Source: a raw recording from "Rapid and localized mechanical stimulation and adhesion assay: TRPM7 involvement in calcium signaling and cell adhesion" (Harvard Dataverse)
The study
The authors built a device that briefly vibrates a soft gel next to a cultured human umbilical vein endothelial cell (HUVEC), and film calcium in cells on gels with different coatings or after siRNA against the ion channel TRPM7.

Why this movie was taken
It is one of many recordings, collected to compare conditions. This one is from the gel-coating series, in the fully coated control: 20 kPa polyacrylamide, Sulfo-SANPAH-activated, full fibronectin, no siRNA, 37 C. Left: DIC. Right: same field, YPet/ECFP ratio of the Cameleon calcium sensor (higher = more calcium), log scale: blue <=1.5, cyan 2.0, green 2.7, yellow 3.7, red >=5. Brightness follows sensor fluorescence; colour in dim areas is unreliable, and YPet saturation lowers the ratio in the brightest pixels. 40x widefield, pixel size not recorded. 20 unevenly spaced frames at 0, 30, 60, 90, 120, 234, 239 s, then every 10 s to 339, then 369, 399, 429 s. The stimulus (about 207 Hz, probe 6 µm from the cell edge per the paper) falls in the unfilmed gap between frames 5 and 6; probe position is not logged. No bleach or drift correction.

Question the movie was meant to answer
Does the calcium ratio differ before and after the vibration, and if so where, when and for how long?

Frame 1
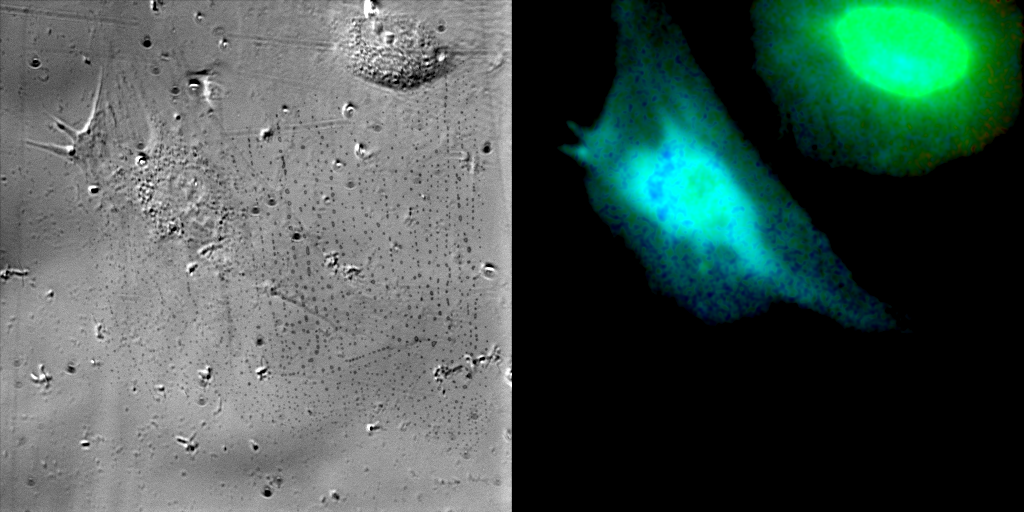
The central cell is an endothelial cell from the umbilical vein lining, a tissue that in life senses flow and stretch. It grips the fibronectin-coated gel, presumably through integrins linked to contractile actin, so gel movement should pull on its adhesions, cytoskeleton and membrane. Endothelial cells normally hold cytosolic calcium near 100 nM by pumping it out or into the ER. Force can raise it through channels such as TRPM7, which is a candidate here, or through IP3-driven ER release. Cameleon reports the rise because calcium-bound calmodulin folds onto its partner peptide, increasing FRET from ECFP to YPet. The vibration tests whether, where and for how long this happens.

Before stimulation, the cell looks at rest: its ratio is near 2 from the cell body into the tapering extension, with no local hot spot. It is well spread, with a granular, organelle-rich centre and spiky processes at one edge, probably retraction fibres or adhesions under tension. The centre fluoresces more strongly mainly because it is thicker; the slightly higher ratio around the nucleus is small and may not be calcium. The neighbour, with a thick body and broad thin skirt, reads higher, about 2.4 around its body and near 2.7 in the skirt on its far side. YPet saturation cannot explain this, because it lowers the ratio and affects only the brightest part. The neighbour may hold more calcium, but an uncalibrated ratio cannot settle that between two cells.

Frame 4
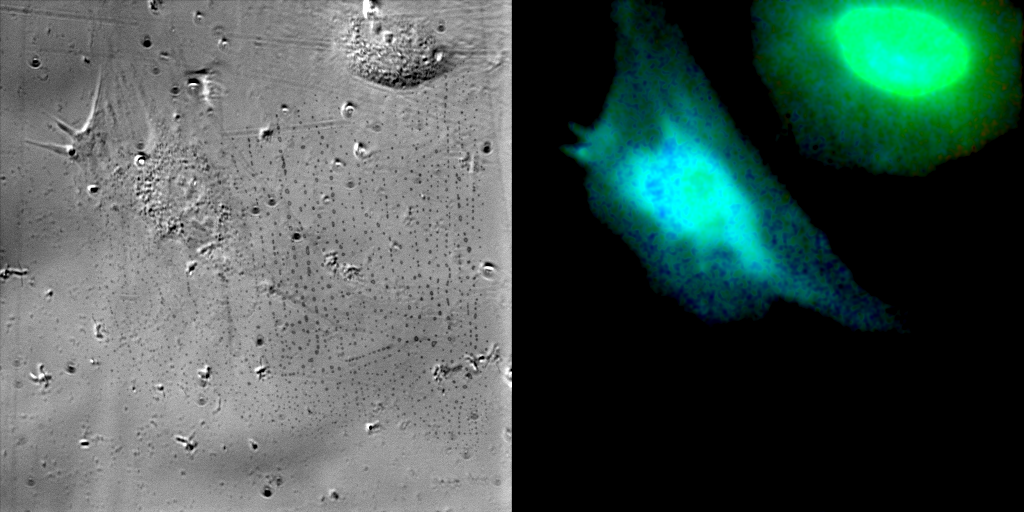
The central cell is holding its calcium steady, with influx and ER leak presumably matched by the plasma-membrane and ER pumps. Its ratio stays near 2 in all four frames, which by the recording schedule run to about 90 s. No wave, local spark or lasting drift appears, and the small speckle changes in its thin margin are no larger than frame-to-frame noise, though a transient shorter than the 30 s sampling could be missed.

The neighbour is not equally quiet. At 30 s a patch of its thin skirt facing the central cell rises from about 2.3 to 2.9, reaching about 3.1 at its centre, then fades in place to about 2.7 at 60 s and 2.5 at 90 s. Equally dim cytoplasm elsewhere varies much less, so this is probably a spontaneous local calcium rise that pumps then clear, perhaps from a few channels opening or a small ER release. It does not spread through the neighbour or into the central cell. Local rises can therefore occur here without the vibration.

The central cell's slightly higher ratio at the nucleus and lower patches over the granular cytoplasm persist, so they are probably fixed effects of organelles, optics or YPet saturation. Neither cell visibly advances or retracts, and the spiky processes hold. For the central cell this is a quiet baseline.

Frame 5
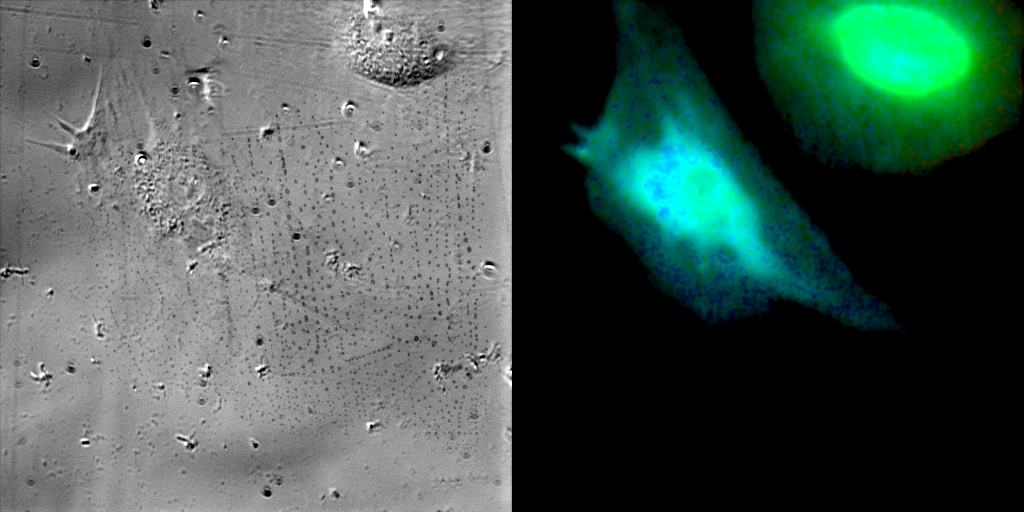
The central cell is still at rest, holding cytosolic calcium near its baseline. By the recording schedule this is the fifth frame, at about 120 s, the last view before the vibration. The ratio stays near 2 from the perinuclear region into the tapering extension. Its thin margins read very slightly higher, with fewer low speckles, but the shift is diffuse, has no origin or front, and is about the size of frame-to-frame variation. A channel opening locally or an IP3-driven ER release would more likely start at one site and spread, so I would not call this signalling; small focus or illumination changes could explain it.

The neighbour has nearly finished clearing its spontaneous rise: the skirt patch facing the central cell is down to about 2.4, so that event lasted roughly a minute and a half. Neither cell changes shape, and the spiky processes hold, so adhesion and contractile tension appear balanced. With about 114 s unfilmed before the next frame, a brief calcium transient could rise and be pumped away unseen.

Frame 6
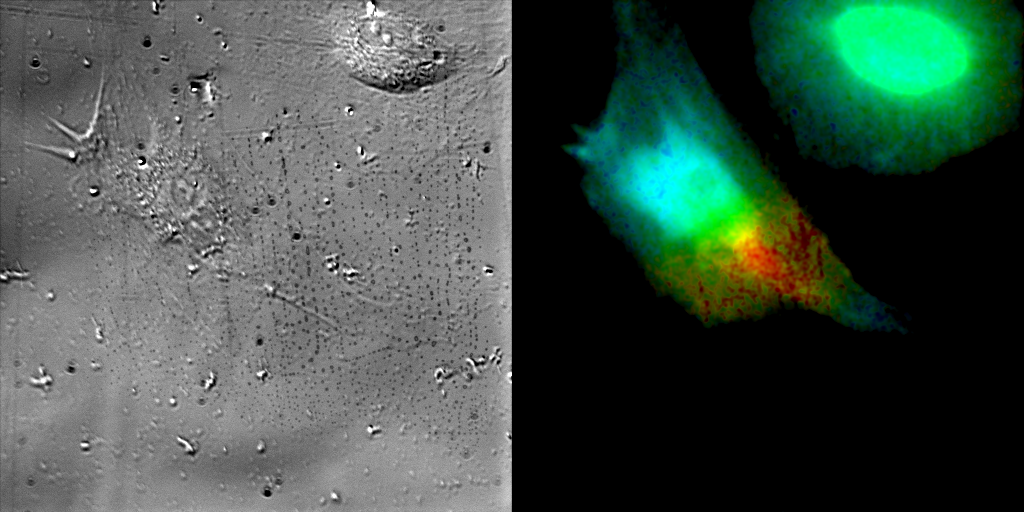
The central cell has now raised its calcium on one side, leaving the rest near baseline. In this first view after the vibration, at 234 s by the recording schedule, a zone across the base of the tapering extension and the margins beside it has risen from near 2 to about 4.5 at its core, with only scattered points at 5 or more. About 40% of the cell's imaged area is raised by more than a quarter. The ratio falls steeply toward the nucleus, which is only about 5% up; the far side of the body and the extension's tip stay near 2. Saturation could hide some rise in the bright body, but the boundary continues into the dim margins, so the confinement is probably real.

Calcium is probably entering or being released here faster than pumps clear it, while buffering limits its spread. In HUVECs vibrated this way at a larger probe distance, about 20% of untreated cells gave such a local rise near the probe and 80% a cell-wide one [PMC3203865], so this cell shows the less common form and the extension's base was probably the side nearest the probe. Stretch-activated influx, perhaps through TRPM7, could start it. One frame cannot show whether this is an advancing wave or a fixed hot spot. The neighbour shows no matching rise; its ratio is a few per cent lower, which the focus change across the gap could explain. The central cell's outline holds, so there is no visible contraction.

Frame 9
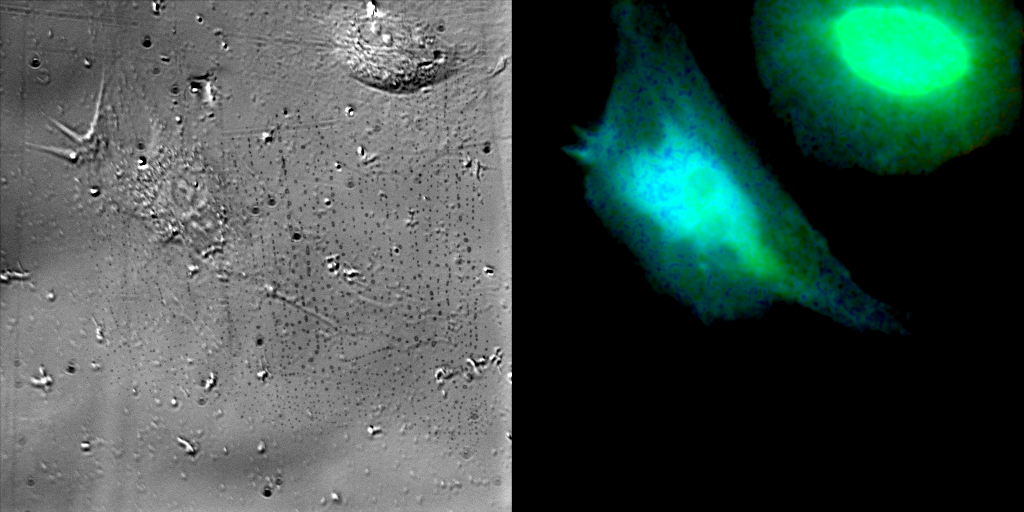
The central cell is now clearing its local calcium rise, so removal has overtaken entry or release. By the recording schedule this interval runs from 234 to 259 s. The ratio at the base of the tapering extension falls from about 4.5 to 3.8 within 5 s, to about 2.8 by 249 s, and to about 2.4 by 259 s, when some 85% of the excess is gone. Pumps in the plasma membrane and ER probably do most of this, with the source shut or greatly weakened.

The zone shrinks in place, with no new area rising. The wide margin and the cell body beside it lose nearly half their excess in the first 5 s, whereas the neck and the equally thin margin facing the neighbour lose only about a quarter and stay highest. Thinness alone therefore does not set the speed; the slower parts are those closest to the peak, where the source may have been. This answers my earlier question: over this period it is a fading hot spot, not an advancing wave. That argues against ongoing self-propagating ER release. In vibrated HUVECs, emptying the ER or blocking phospholipase C left mostly local rises, while chelating external calcium abolished the response in most cells [PMC3203865]. Influx with little ER amplification therefore fits best, though the unfilmed onset cannot exclude a brief local release. The cell keeps its outline, and the neighbour shows no matching response.

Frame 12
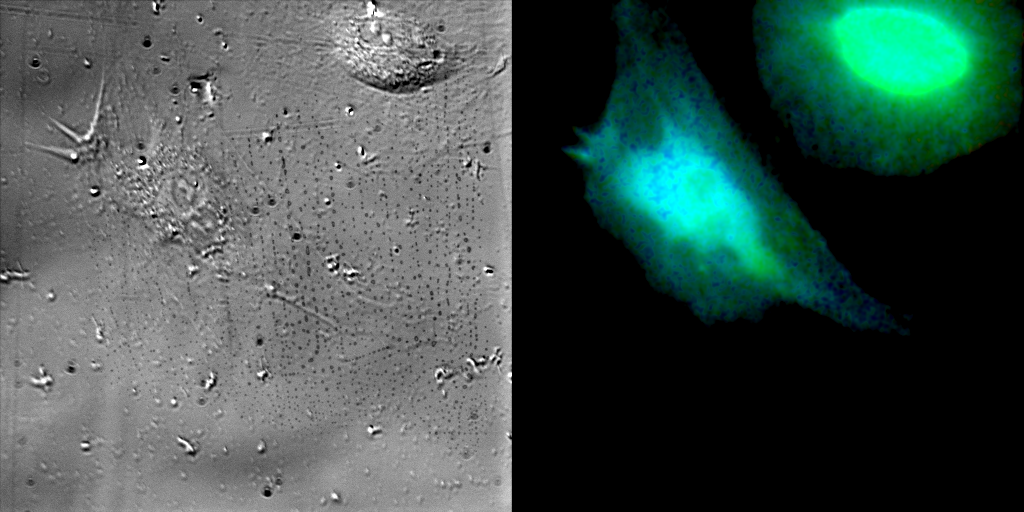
The central cell has largely stopped clearing its local calcium rise and now holds a small residue at the base of the tapering extension. By the recording schedule this interval runs from 259 to 289 s. The neck and the margin facing the neighbour stay at roughly 2.3–2.5, wavering slightly with no steady fall, while the rest of the body and the extension's tip remain near 2. Recovery therefore has two phases: a steep drop over the first 25 s filmed, then a near-plateau.

Pumps slow as calcium nears rest, so a weak remaining source could nearly balance them. That source could be a few open membrane channels, perhaps TRPM7 or store-operated entry, or slow release from organelles such as mitochondria; the ratio cannot tell these apart. The residue sits where the peak was, which favours real calcium over a general optical drift, though a small local sensor offset is possible. No second rise or visible contraction follows, and the neighbour is unchanged.

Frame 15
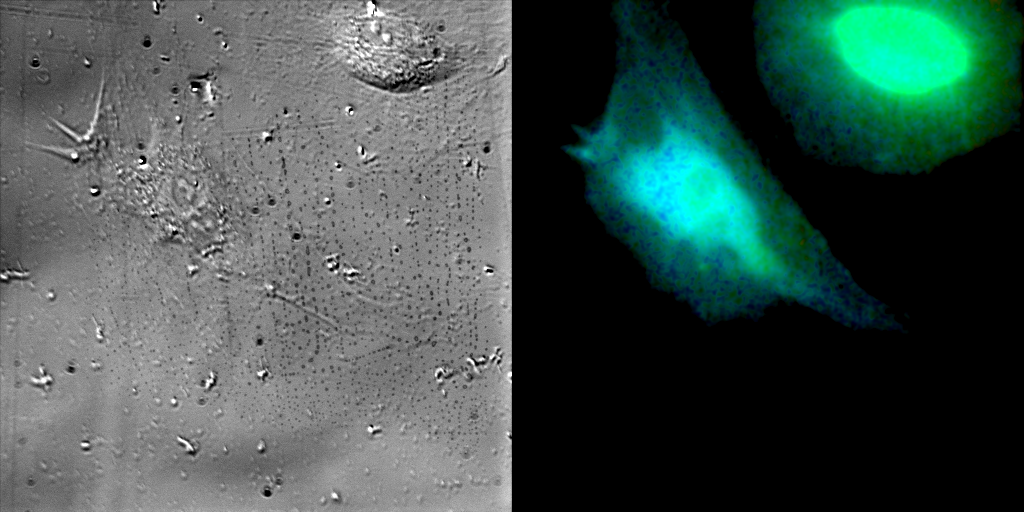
The central cell has settled into a nearly steady state, with calcium around its nucleus and in the extension's tip near rest and a faint residue at the extension's base. By the recording schedule this interval runs from 289 to 319 s. The neck wavers between about 2.2 and 2.4 and ends slightly lower, but it rises again on the way. I would call this neither further clearance nor an oscillation, because the swings are about as large as the frame-to-frame flicker and 10 s sampling barely resolves them.

The margin facing the neighbour stays raised at least as much as the neck, at about 2.3–2.5, so the residue has now lasted about a minute with no sign of spreading. That fits a weak leak balanced by slow pumping, but a small local sensor or background offset becomes harder to exclude the longer it stays flat. Neither the main source nor a regenerative ER release has visibly restarted. The cell keeps its outline and spiky processes, so no contraction has followed, and the neighbour remains stable.

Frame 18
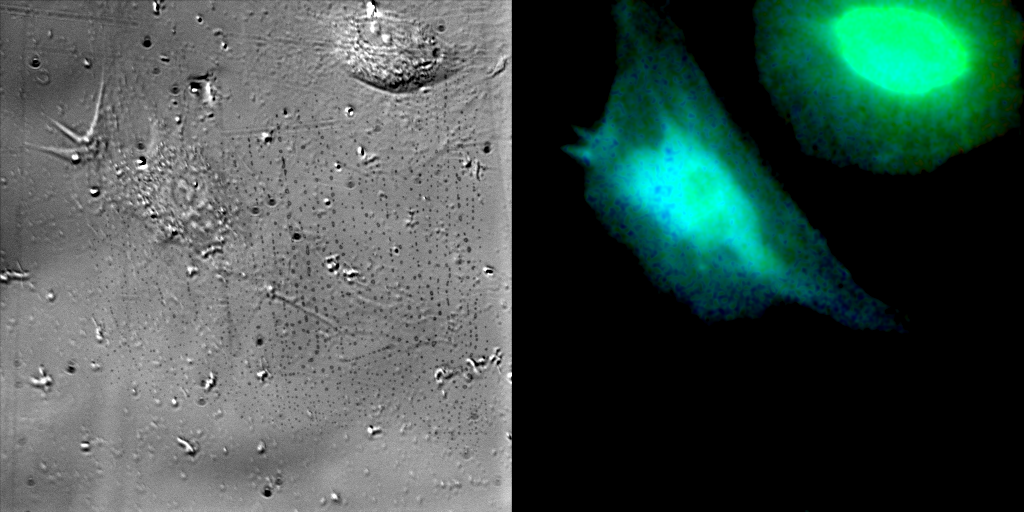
The central cell is probably finishing its calcium clearance, with the faint residue at the extension's base now starting to fade. By the recording schedule this interval runs from 319 to 369 s. Through 339 s the neck stays at about 2.2–2.3, while the margin facing the neighbour falls from near 2.5 to 2.3. By 369 s that margin has lost most of its excess, at about 2.2 against a resting 2.1, and the neck is only slightly lower, near 2.2.

This margin stayed as high as the neck during the fast phase, so its earlier finish now is a small difference, not a repeated order. Its larger membrane area per volume may help the pumps there. If the fall is real, a fixed sensor offset becomes less likely and a weak, dwindling leak more likely, from membrane channels or organelles. The change is small and rests on few frames, so later frames must confirm it. No second rise appears, the cell keeps its outline and spiky processes, and the neighbour shows no change beyond flicker.

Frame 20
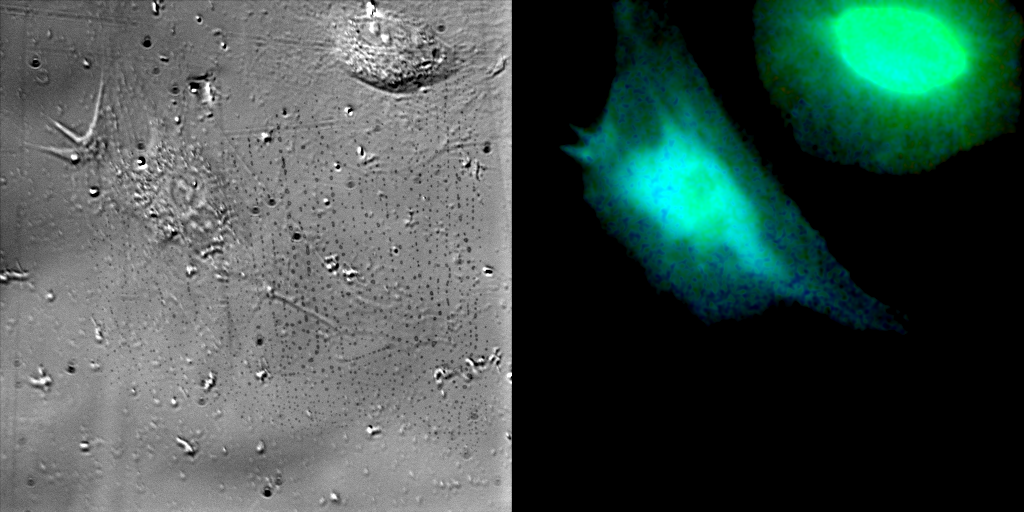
The central cell has completed its calcium clearance: the residue at the base of the extension keeps fading and ends near 2, its level before stimulation. By the recording schedule this interval runs from 369 to 429 s. The neck slips from about 2.2 to near 2.1 by 399 s, then to 2.0, while the slightly higher ratio at the nucleus persists. This confirms the tentative fall in my last note and makes a fixed sensor offset unlikely. The low speckles in the thin margins are back at their resting frequency, as expected once calcium is cleared.

So the ratio did rise after the vibration, strongly only across this base and the margins beside it. Most of the excess cleared within 25 s of the first view, and the remainder over two to three minutes. A source that shuts, then leaks weakly against slowing pumps, would fit. The cell keeps its shape. In the neighbour, the skirt patch that rose spontaneously at 30 s ends slightly higher again at 429 s, about 2.5 against 2.3 at 399 s; this is one dim, final frame, so a second local rise is only possible. The unfilmed onset leaves the vibration as the likely trigger, and TRPM7 untested.

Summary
An adherent endothelial cell keeps cytosolic calcium low by pumping it out or into the ER. Pulling on its adhesions and membrane can open channels or trigger ER release. Times here follow the recording schedule. From 0 to 120 s the central cell rested, with a ratio near 2 and no local activity, while the neighbour had a small spontaneous rise in its skirt at 30 s that faded by about 120 s. At 234 s, the first view after the vibration, the central cell's calcium was high (about 4.5 at the core) in a zone across the base of the tapering extension, while the nuclear region and the extension's tip stayed near 2. The zone faded in place, to about 2.4 by 259 s. A weak residue eased slowly to about 2.2–2.3 by 339 s, then to near 2 by 429 s. Pumps probably did most of the clearing, against a source that shut early and perhaps leaked weakly. The cell showed no clear contraction, and the neighbour showed no rise matching the response.

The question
The movie answers this partly. The ratio does differ: the five frames from 0 to 120 s stay near 2, whereas the 234 s frame (labelled 113 s) reaches about 4.5, with scattered points at 5 or more. The rise is strong only at the base of the extension and its margins; about 40% of the imaged cell is raised by more than a quarter, and the far third hardly changes. Frames at 239–259 s show most of the clearance, those to 339 s the residue, and those at 369–429 s the return to rest. The elevation therefore lasted at least 25 s strongly and roughly two to three minutes in total. Onset, true peak and any early spread fell in the 114 s gap. Vibration is the likely trigger but not a proven one: the probe position is unlogged, and the neighbour shows that smaller local rises can occur without it. Another fully coated cell of the series (2011-04-20_NORMAL-D1-C4) also rose locally in its first view after vibration and faded in place, which supports the link. TRPM7's role is untested.

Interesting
First, calcium stayed high at the extension's base with little rise in the nuclear region and none at the tip. In vibrated HUVECs, local rises near the probe occurred in about 20% of untreated cells and in most cells with emptied ER stores or blocked phospholipase C [PMC3203865]. This cell may therefore have let calcium in near the probe without much ER amplification; clustered channels or adhesions could also contribute. I am confident of the confinement during the filmed decay, but not of its cause. Logging the probe, moving it around one cell and filming continuously through the stimulus would separate these.

Second, clearance was biphasic: a fast fall with a time constant of roughly 10 s at the neck, then a small residue fading over minutes. The wide margin and body side fell first, while the neck and the equally thin margin facing the neighbour stayed highest, so closeness to the source explains the order better than thickness. A lingering leak or organelle release could explain the residue. The fast phase is clear; the slow one is small, and the ratio is not linear in calcium. Removing external calcium just after the peak, or blocking SERCA or mitochondrial uptake, would test it.

Third, the neighbour had a higher resting ratio and did not respond to the vibration, yet a patch of its skirt rose from about 2.3 to 2.9 at 30 s, faded, and may have risen weakly again at 429 s. Saturation cannot produce the higher ratio, since it lowers it. The neighbour may have been too far from the probe or differently loaded with calcium, and its skirt may have leaky or spontaneously opening channels. Filming it faster without vibration, and calibrating with ionomycin and EGTA, would tell.

